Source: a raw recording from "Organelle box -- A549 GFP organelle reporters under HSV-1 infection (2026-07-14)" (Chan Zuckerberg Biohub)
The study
Live A549 human lung adenocarcinoma cells, each well carrying one GFP-tagged organelle marker, are left uninfected or given mCherry-tagged herpes simplex virus 1 (HSV-1) at MOI 3 and imaged every 3 h on a spinning-disk confocal.

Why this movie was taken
It is one of 32 infected fields (wells C1, D1) filmed with this marker; 16 uninfected fields (wells A1, B1) are the control. The collection records organelle, cell shape, nuclear and viral signals together; this field was not chosen for what it shows. Four panels of one field: top left, GFP-NCLN (endoplasmic reticulum marker), maximum projection that may not span the whole cell depth; top right, label-free phase, one plane; bottom left, the virus's mCherry, which fills infected cells, one plane; bottom right, Hoechst (DNA), one plane. Six frames at 0, 3, 6, 9, 12 and 15 h after virus addition; 0.351 µm per pixel. Fluorescence is shown at fixed contrast with gamma 0.7, and the brightest parts can saturate. Bleaching, drift and focus are uncorrected. Cells can move, divide or detach unseen between frames.

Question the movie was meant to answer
Do the ER marker, cell shape, nuclear DNA stain and viral mCherry change over 15 h after virus addition and, if so, when, how, and in which cells?

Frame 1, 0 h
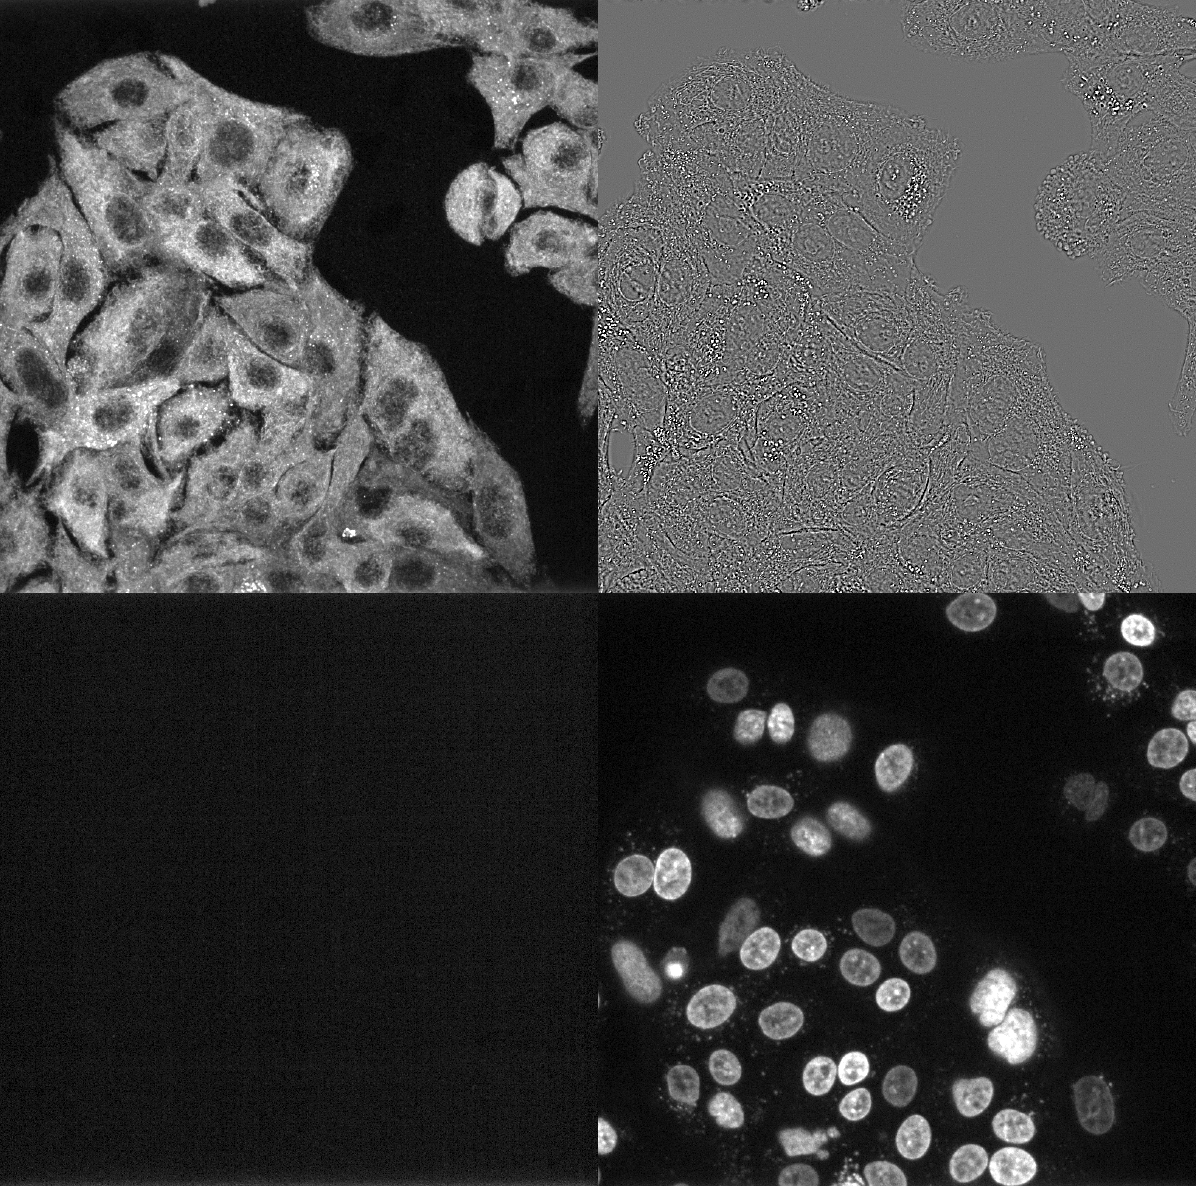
These A549 cells are lung epithelial cells growing as flat, adherent sheets, with a cell-free gap between two islands. GFP-NCLN marks nicalin, an ER membrane protein that, from other work, belongs to a complex helping multi-spanning proteins insert as ribosomes make them. The marker fills each cytoplasm as a fine, dense network and leaves the nuclei dark, as expected for ER; its level varies from cell to cell.

HSV-1 will test this system from two sides. In other studies, capsids travel along microtubules to nuclear pores, and viral DNA replicates in nuclear compartments that push host chromatin aside. Viral glycoproteins are made at the ER, and capsids leave through the nuclear envelope, which is continuous with it. Infected cells often then round up.

At 0 h no cell shows mCherry above background, so viral expression is not yet detectable; this cannot tell which cells have taken up virus. Most cells are spread, with oval nuclei whose Hoechst texture shows condensed chromatin foci and darker areas, probably nucleoli. A rounded cell facing the gap holds two closely apposed nuclei, perhaps a recent division, and one small, intensely stained nuclear body suggests a dying cell. Such variation predates any viral effect.

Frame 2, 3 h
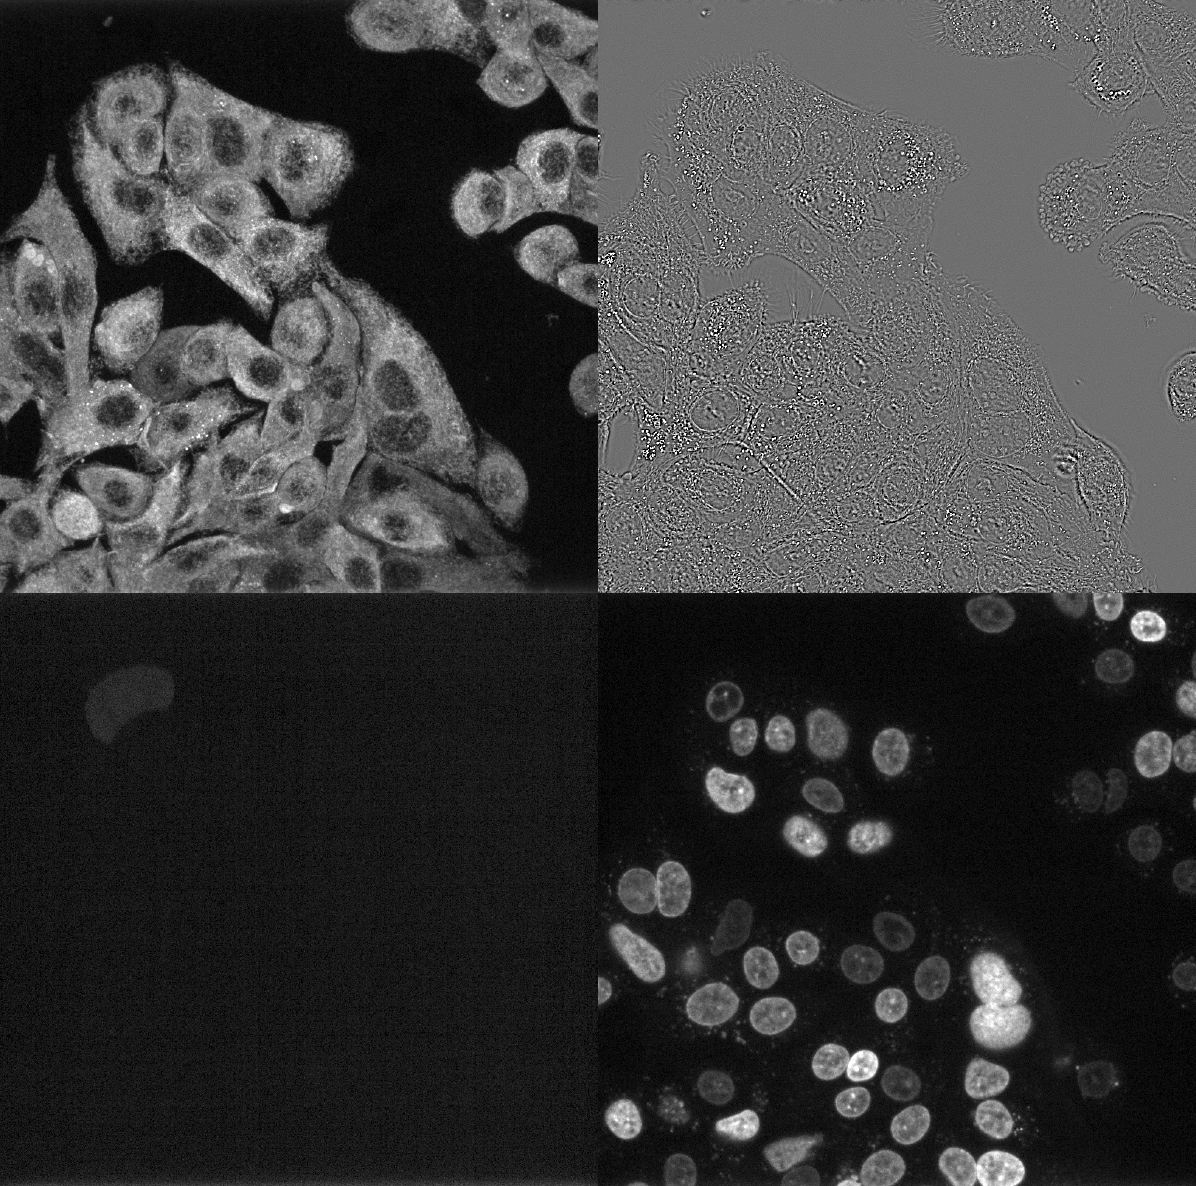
The first cell has switched on detectable viral expression: mCherry faintly fills one cell at the tip of the large island, including its nucleus, and skirts a smaller neighbour. Its Hoechst stain now forms a rim around a darker interior with one bright spot, where chromatin was more even at 0 h. This fits viral replication compartments beginning to push chromatin outward, though a focus shift could contribute. Its ER marker remains spread through the cytoplasm.

The wider change is mechanical. Cells inside the island have pulled apart, opening a gap crossed by fine processes, probably retraction fibres, and several are more compact or rounded, so cells cover about a tenth less ground than at 0 h. Three uninfected fields did the opposite, spreading over the same 3 h, which makes ordinary motility an unlikely cause. Nearly all the retracting cells lack mCherry, so they are probably responding to infection below detection, to the inoculum itself or to signals from infected cells. Nicalin gathers into bright round bodies in a few cells, of unknown cause.

The paired nuclei facing the gap have moved apart, with a cell boundary between them, supporting recent division.

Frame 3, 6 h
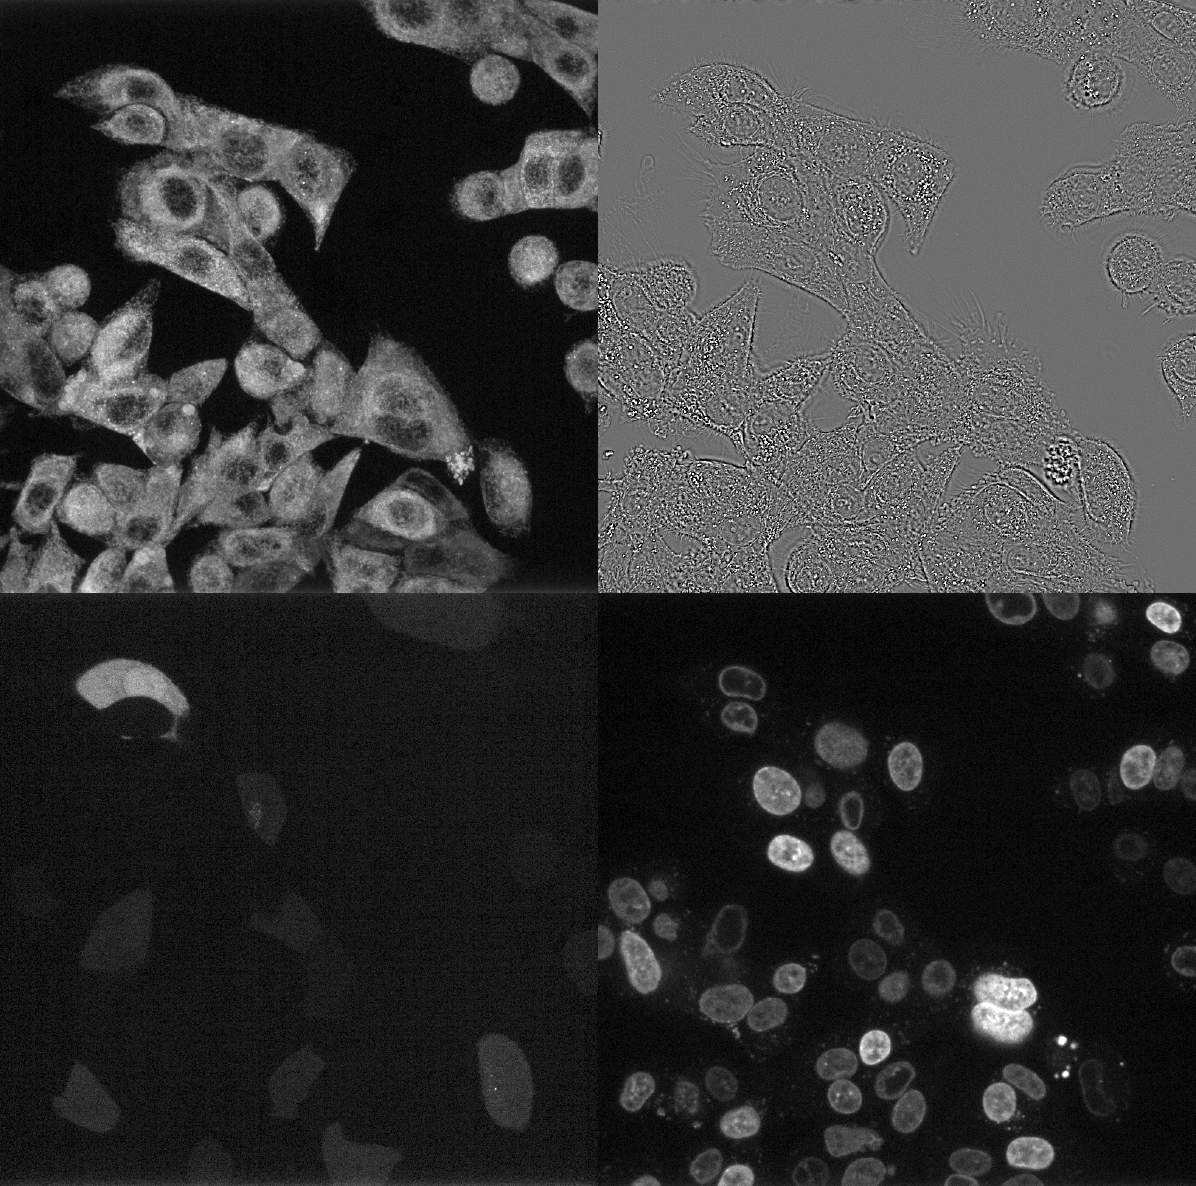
Viral expression has spread from one cell to about a dozen. The first cell now fills strongly with mCherry, while the others are faint and staggered, as expected if cells differ in dose or in how fast they start viral transcription; in Vero cells onset also varied by more than 3 h at MOI 5 (PMC5671993).

The nuclei support replication: the first cell's Hoechst is now a thin rim around an almost empty interior, and several newly mCherry-positive cells show similar rims, while many negative nuclei keep mottled chromatin. The neighbour it curves around is part-way there: its chromatin has begun to clear toward a rim although its mCherry is at the limit of detection, where glow from the bright cell could account for it. Clearing may therefore start before the reporter is obvious.

The sheet is breaking into strands as cells retract into spindles or round up, while uninfected cells keep spreading over these hours. Some rounded cells lack mCherry, so adhesion loss probably precedes detectable expression. Nicalin stays cytoplasmic but begins to veil nuclei, as expected when rounding stacks ER above them in projection. Beside the large binucleate cell, a granular body with intensely stained DNA fragments suggests apoptosis, without evident mCherry.

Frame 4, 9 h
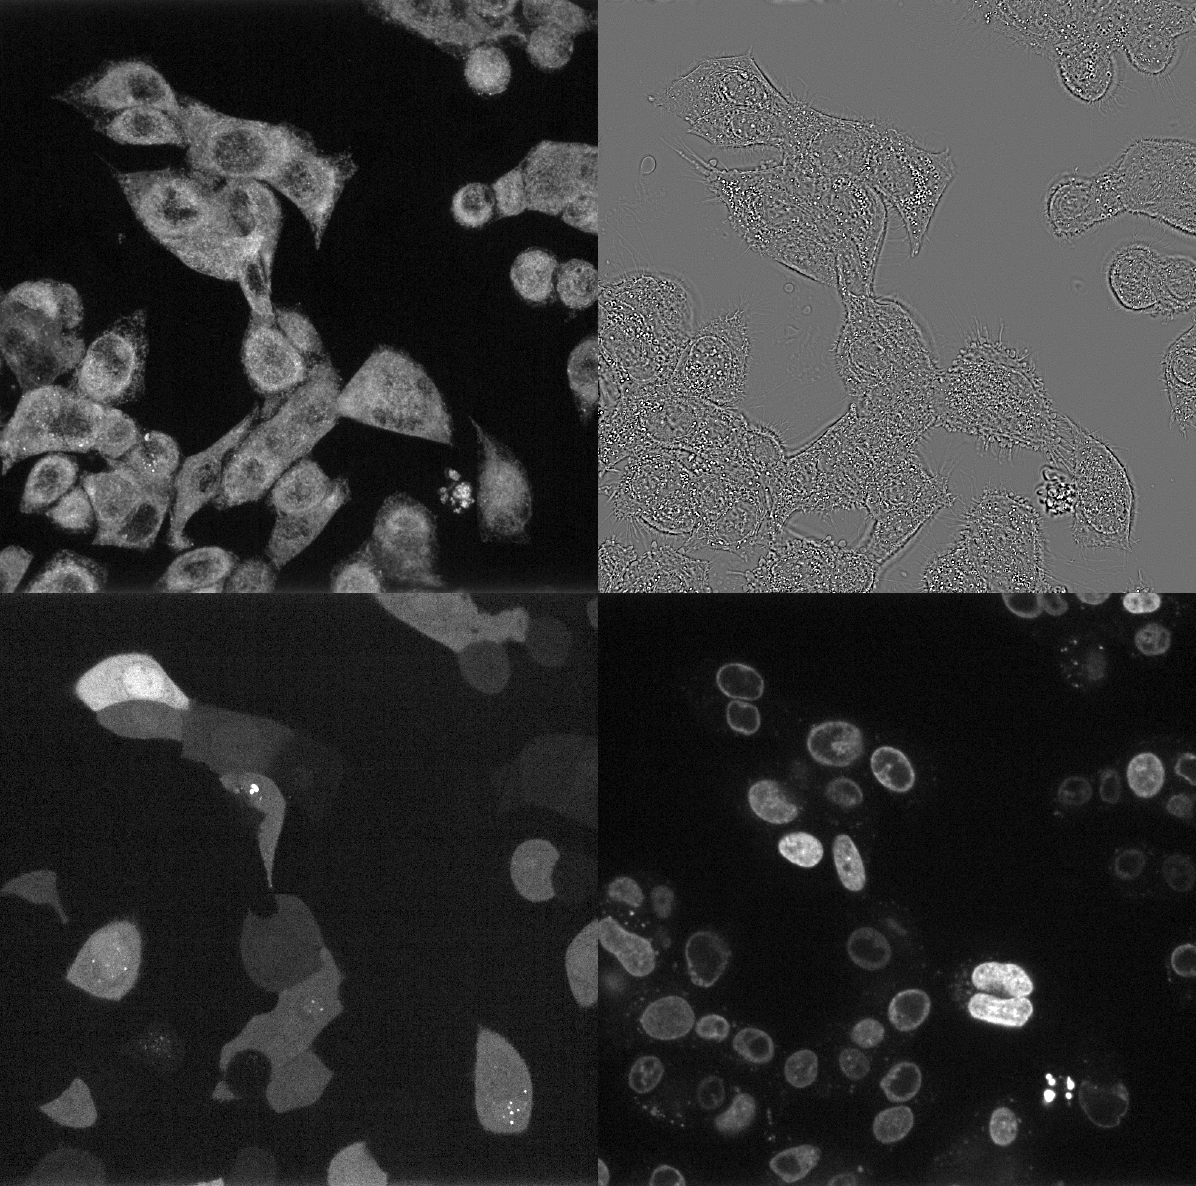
Viral expression has become the field's dominant change: roughly twenty cells now carry mCherry, and many earlier positives are brighter. The first cell is brightest, with its nucleus brighter than its cytoplasm. The neighbour it curved around and the next cell along have clearly switched on. Six hours behind fits a late start from the original inoculum; spread from the first cell is possible but unproven.

Host chromatin changes with this switch: the neighbour's clearing, begun by 6 h, is now a complete rim, and the next cell's chromatin is partly cleared. At the far end of the same strand a cell with only faint mCherry already has a clear rim, so clearing does not scale with reporter brightness. By contrast, the large binucleate cell stays mCherry-negative with dense, textured DNA.

That cell has nevertheless contracted, and nicalin now veils its nuclei, probably because the thicker cell stacks ER above them in projection. Most nuclei in the field are losing their dark ER-free outline in the same way, whereas those of uninfected cells stay dark. A rounded cell below the upper island, negative at 6 h, is now faintly positive, so rounding can precede detectable expression. mCherry puncta in several cells could be lysosomal or aggregated protein. The apoptotic body has broken up further.

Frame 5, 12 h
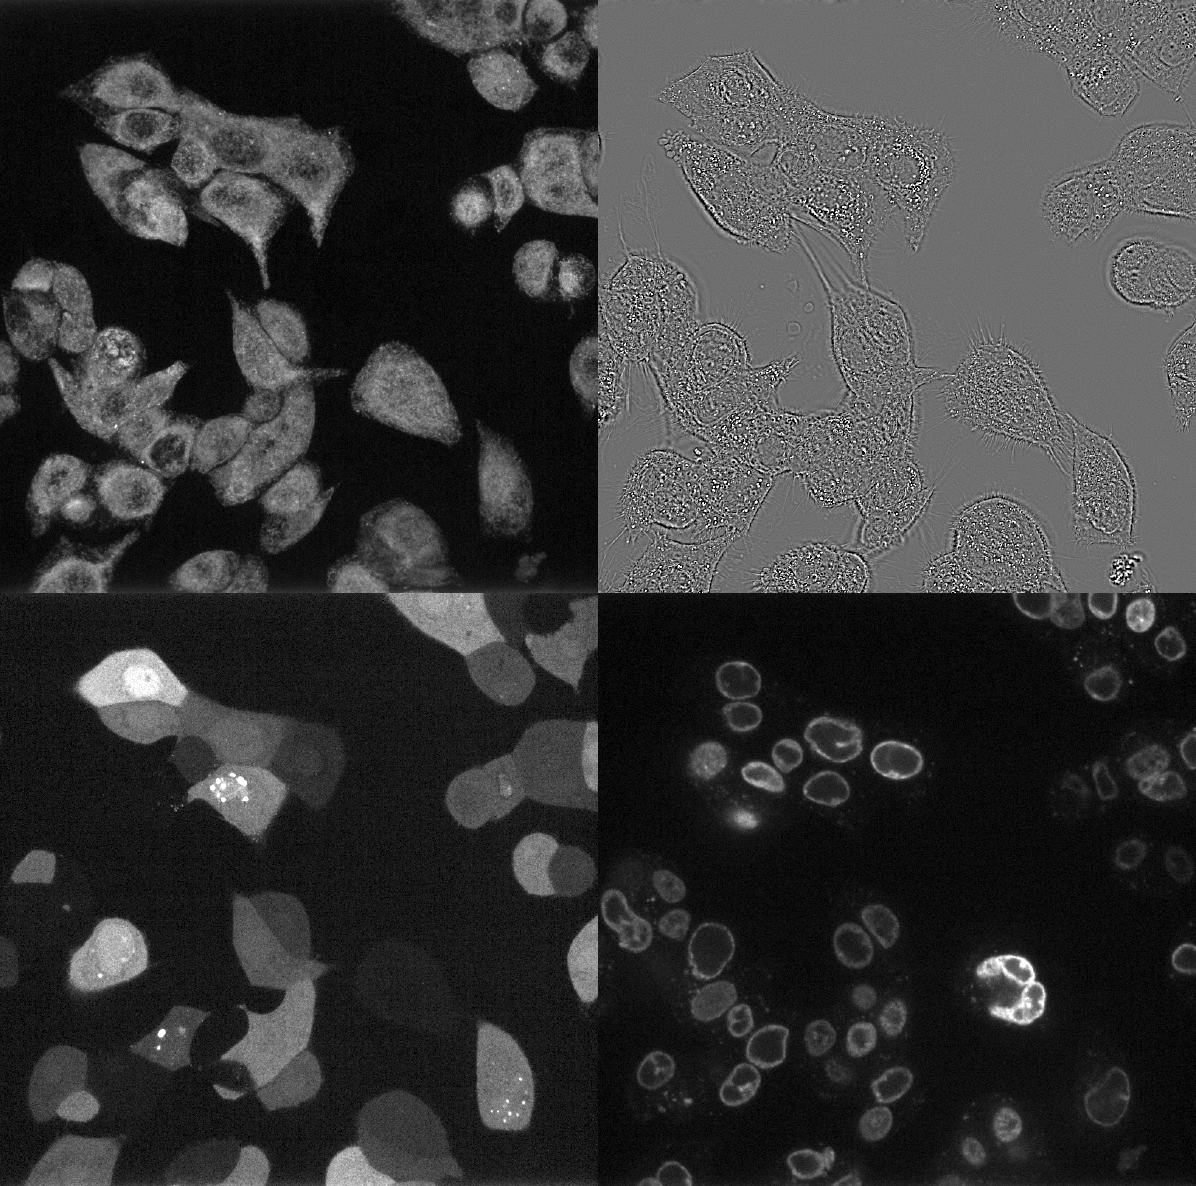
Infection now reaches most cells in the field: many earlier positives have brightened, and cells that were dark at 9 h have switched on. The large binucleate cell is the clearest case. Its nuclei were dense and mCherry-negative at 9 h; now mCherry is just detectable, and its strongly stained chromatin has become lobed rims around cleared spaces. This fits viral compartments expanding within three hours, though nuclear deformation as the cell contracts could contribute. Clearing at such faint mCherry suggests that reporter brightness lags behind replication.

In the upper island, the next cell's partly cleared chromatin is now a rim too. At that island's edge, three nuclei without clear mCherry differ: one keeps mottled chromatin, one has a thick chromatin rim, and one is intensely stained and out of focus.

Retraction has nearly stopped, with cell cover barely below its 9 h value and the islands joined by thin processes. In one strongly positive, rounded cell, the nicalin ring has become coarse patches over the nucleus, probably ER remodelling or stacking. An mCherry-negative cell also looks lumpy, so this is not restricted to reporter-positive cells. mCherry puncta have multiplied in one upper-island cell. The apoptotic remnant has lost its intense DNA stain.

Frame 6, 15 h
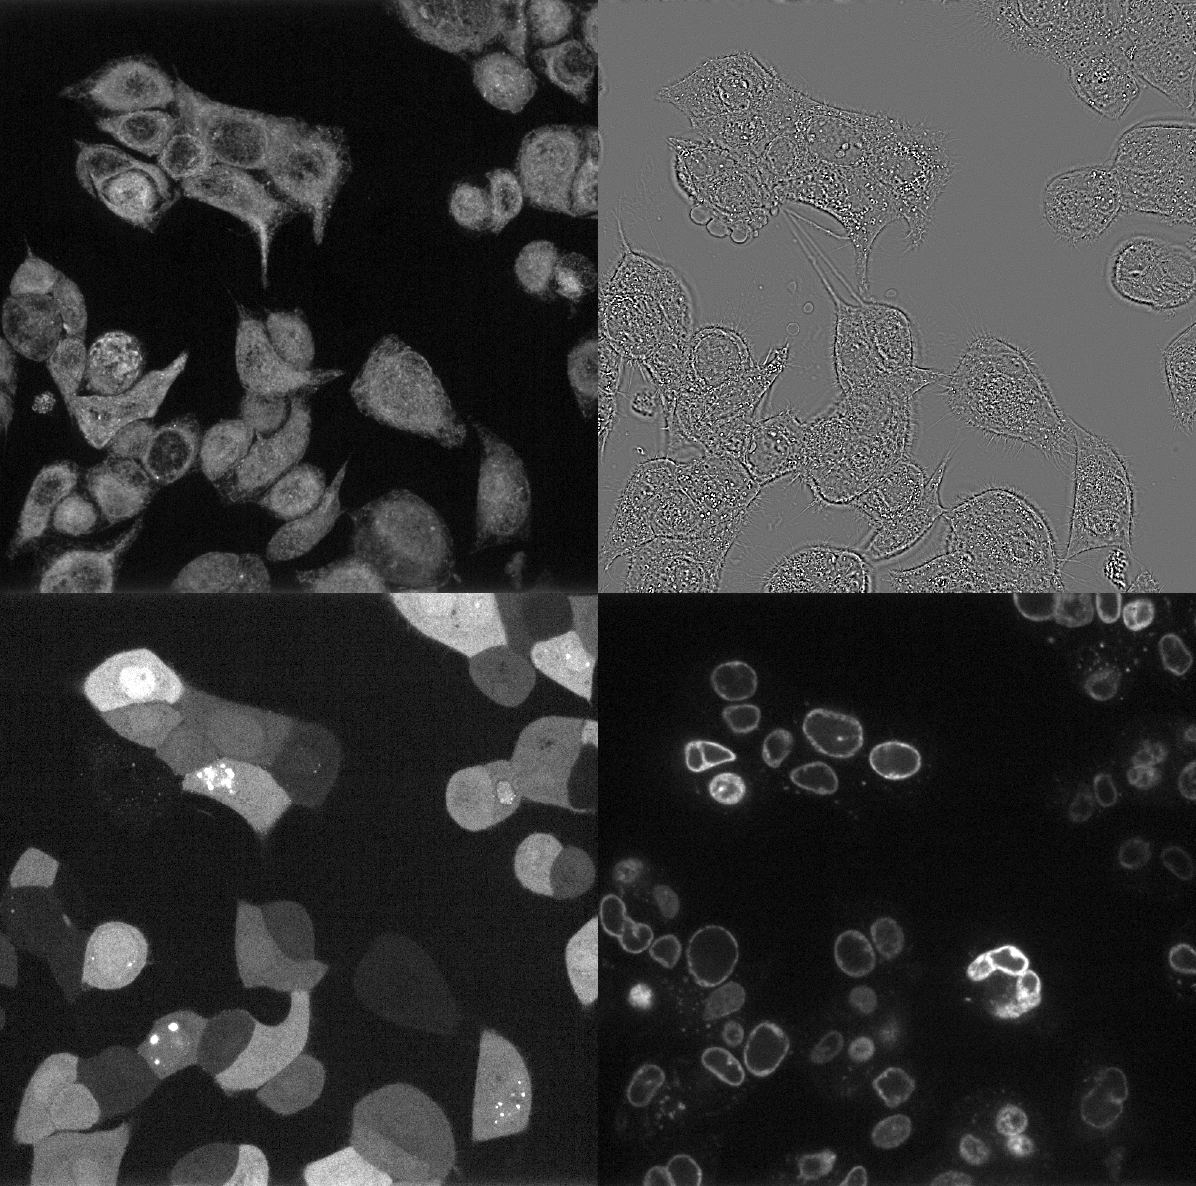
Viral expression is still filling in late-starting cells: the small cell in the middle of the upper island and several in the lower island have brightened or switched on, while the first cell keeps its bright, nucleus-enriched mCherry.

The clearest nuclear change is at the upper island's edge, where one cell curves around a rounded, blebbing neighbour. The curving cell's nucleus is now a wedge-shaped chromatin rim with a septum, and very faint mCherry lies over it, about as weak as in the binucleate cell. A late viral start with replication ahead of the reporter is therefore likely, with squeezing by the neighbour shaping the nucleus. The rounded cell shows dense chromatin and no diffuse mCherry above background. Three nuclei lay here at 12 h and only two are in view now, so which of them became the wedge is uncertain.

In the binucleate cell, chromatin rims have sharpened while mCherry has risen but stays faint, again suggesting that the reporter lags. A new granular body with intense DNA beside the lower island suggests another death, without evident mCherry. Retraction has stopped, and tethers persist. Nicalin stays patchy in the rounded positive cell but reticular or diffuse in most others, now overlying nuclei that once stood out dark.

